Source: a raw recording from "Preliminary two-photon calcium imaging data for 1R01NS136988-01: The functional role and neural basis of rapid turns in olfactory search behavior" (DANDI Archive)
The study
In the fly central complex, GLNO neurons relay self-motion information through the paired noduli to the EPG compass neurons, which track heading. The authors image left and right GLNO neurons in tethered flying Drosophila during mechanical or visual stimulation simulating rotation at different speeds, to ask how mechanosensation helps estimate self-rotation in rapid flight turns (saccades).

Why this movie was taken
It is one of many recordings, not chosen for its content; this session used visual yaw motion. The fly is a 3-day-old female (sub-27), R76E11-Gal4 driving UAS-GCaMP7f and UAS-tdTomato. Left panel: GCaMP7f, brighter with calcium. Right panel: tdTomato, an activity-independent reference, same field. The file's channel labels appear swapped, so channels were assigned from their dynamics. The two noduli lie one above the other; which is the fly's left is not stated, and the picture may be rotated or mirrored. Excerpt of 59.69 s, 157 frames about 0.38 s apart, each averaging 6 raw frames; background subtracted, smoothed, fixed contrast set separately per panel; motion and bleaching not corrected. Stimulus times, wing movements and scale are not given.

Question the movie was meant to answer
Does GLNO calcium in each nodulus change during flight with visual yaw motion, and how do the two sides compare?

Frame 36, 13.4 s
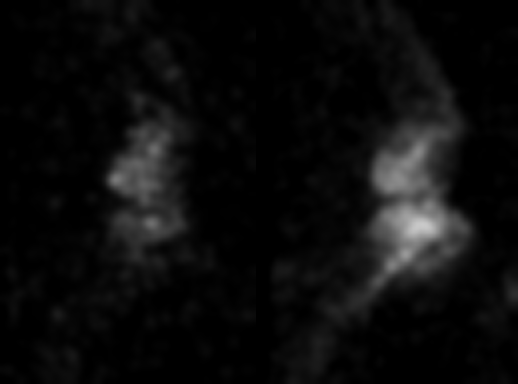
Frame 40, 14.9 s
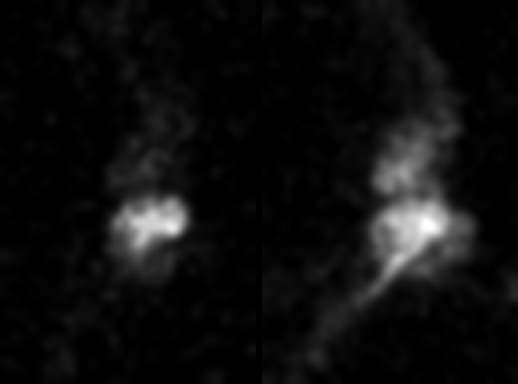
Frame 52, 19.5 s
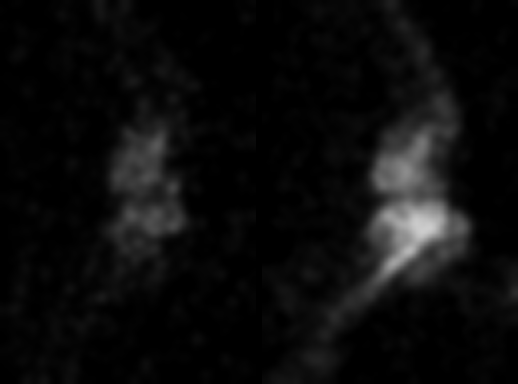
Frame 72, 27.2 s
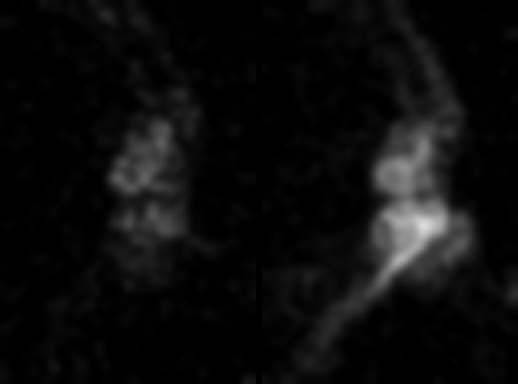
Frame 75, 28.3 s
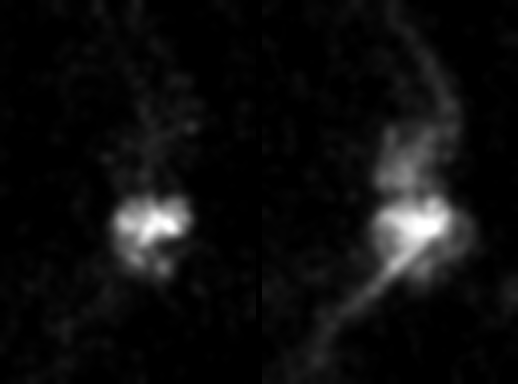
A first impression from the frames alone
The upper GLNO population quietens before the lower one fires. Seen: before several lower-side rises, upper-arbor GCaMP7f fades for one or two frames while the lower arbor is still at its quiet level. The lower then jumps or climbs, in two cases to display saturation within one frame. Established: GCaMP7f decays slowly, so upper spiking probably fell even earlier than its signal. Inference: inhibition triggered by the burst cannot cause this first decline. One signed rotation signal feeding two sides with separate thresholds could, giving a narrow band near zero in which both are weak. Early subthreshold or release-driven inhibition from the lower side remains possible. The 36.3 s and 41.3 s handovers show no clear lead.

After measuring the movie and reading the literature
Either side may dim before the other brightens
When activity swaps between the left and right members of a fly turn-sensing nerve-cell pair, the active side dims before the other lights up in a minority of swaps, about equally often in each direction, so it is not a special habit of the upper side; the cause is not settled by these movies.

The two noduli take turns: upper and lower GLNO calcium are anticorrelated at -0.83 in this movie. The first reader noticed the upper side fading before lower-side bursts.

The fades exist, but as a minority pattern. In three of the five named cases (12.2, 13.8-14.5 and 52 s) the upper side clearly dims with the lower at its quiet level; at 27.4 s the lower has begun to rise, and near 33 s the fade is modest. With a strict definition, three of six upper-to-lower handovers show it here, and three of six in the opposite direction. Across five movies from three flies the counts are 16/37 and 13/39, and the size of the prior fall does not differ (p 0.51), although equality is not proved. Similar dips occur in 81/376 windows with no handover, so some leads are coincidence. The measured lag also depends on threshold; at a low threshold four movies show rise before fall in both directions. A fourth fly, movie 175, is co-active and does not repeat it. Two measures lean towards the reader: movie 166 looks upper-led, and both-weak episodes number 15 upper-to-lower against 10.

Focus loss is not the main cause, though tdTomato is somewhat low at f37 and f88. Averaging six raw frames matters more, since most leads last one 0.38 s frame.

What causes it is inferred. A shared drive pushing the sides in opposite directions explains two-way leads without an upper-specific rule. In simulations, overlapping tuning with a cooperative indicator does so, but so do models with a threshold gap. GCaMP7f is cooperative, Hill coefficient 3.1 in purified protein. I first took the disappearance of both-weak frames after a root transform as support for overlap; the same transform erases them in gap models, so that argument is withdrawn. Strongly cooperative overlap also gives longer lags than observed. I prefer overlap mainly because downstream P-EN neurons have overlapping tuning with roughly constant total activity. The reader's gap remains possible. His exclusion of burst-triggered inhibition is weaker than stated, as the dye can hide early weak firing.

No stimulus or wing trace is in the file, so the link to rotation, and the order of spikes, are untested. The record reports no results and I found no source paper. The nearest paper opened, PMC5440168, already shows flip-flopping in the noduli one synaptic step downstream. The remainder is a modest new instance in GLNO during flight. The 15.7 Hz frames aligned to yaw would decide.

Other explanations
1. Separate thresholds with a dead band near zero rotation (the reader's idea): about 25%, within the family above. Predicts leads both ways, as seen; not excluded by lag, both-weak fraction or root transform. Needs the stimulus and wing traces.
2. An upper-specific early fall or early inhibition by the lower side: about 10%. Against: L to U leads 13/39, main 3/6 each way. For: movie 166 and the 15:10 episode count.
3. Chance dips preceding unrelated rises: a partial contributor; 81/376 control windows against 29/76 handovers.
4. Motion, focus or bleaching as the main cause: about 3%; f37 and f88 could exaggerate two quiet readings.
The claim that burst-triggered inhibition cannot cause the first decline is weaker than stated: a supralinear indicator can hide weak early firing.

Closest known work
PMC5440168 (opened), nearest: left and right P-EN calcium in the paired noduli flip-flops with angular velocity in walking Drosophila; overlapping sigmoid tuning, roughly constant total. Same: paired noduli, reciprocal calcium. Differs: P-EN, not their GLNO input; walking; GCaMP6f; handover order is not analysed in the passages read. Left as new: only that similar flip-flopping, with two-way dimming at some handovers, is seen in GLNO in flight.
PMC10175609 (opened): two mirror-image locust CL2 neurons with opposite yaw preference; species, cell type and method differ.
PMC9477501 (passages): GLNO neurons provide input to PEN neurons; anatomy only.
PMC10354172 (passages): bee TN noduli neurons have no or weak yaw responses.
PMC10060165 (passages): jGCaMP7f Hill coefficient 3.1.

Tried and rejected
Root-transform linearisation as a test for overlap: rejected as non-diagnostic after running it on gap models. Both-weak fraction as a test against a gap: also rejected, since linear-indicator gap models match it. Motion and focus: no main role. Upper-to-lower optical spill: slopes -0.13 to 0.11 in U plateaus, not supported. Hysteresis: inconsistent across movies.
Processing: 6-frame averaging (0.38 s) can create or hide a one-frame lead; most leads are one frame. Projection is unlikely to cause it, as the two sides are separate in the image. The excerpt (raw frames 412-1353 of 3972) gives only 6 strict handovers per direction, so rates in the full session may differ. ROIs were scaled to their own range, so lag depends on threshold.

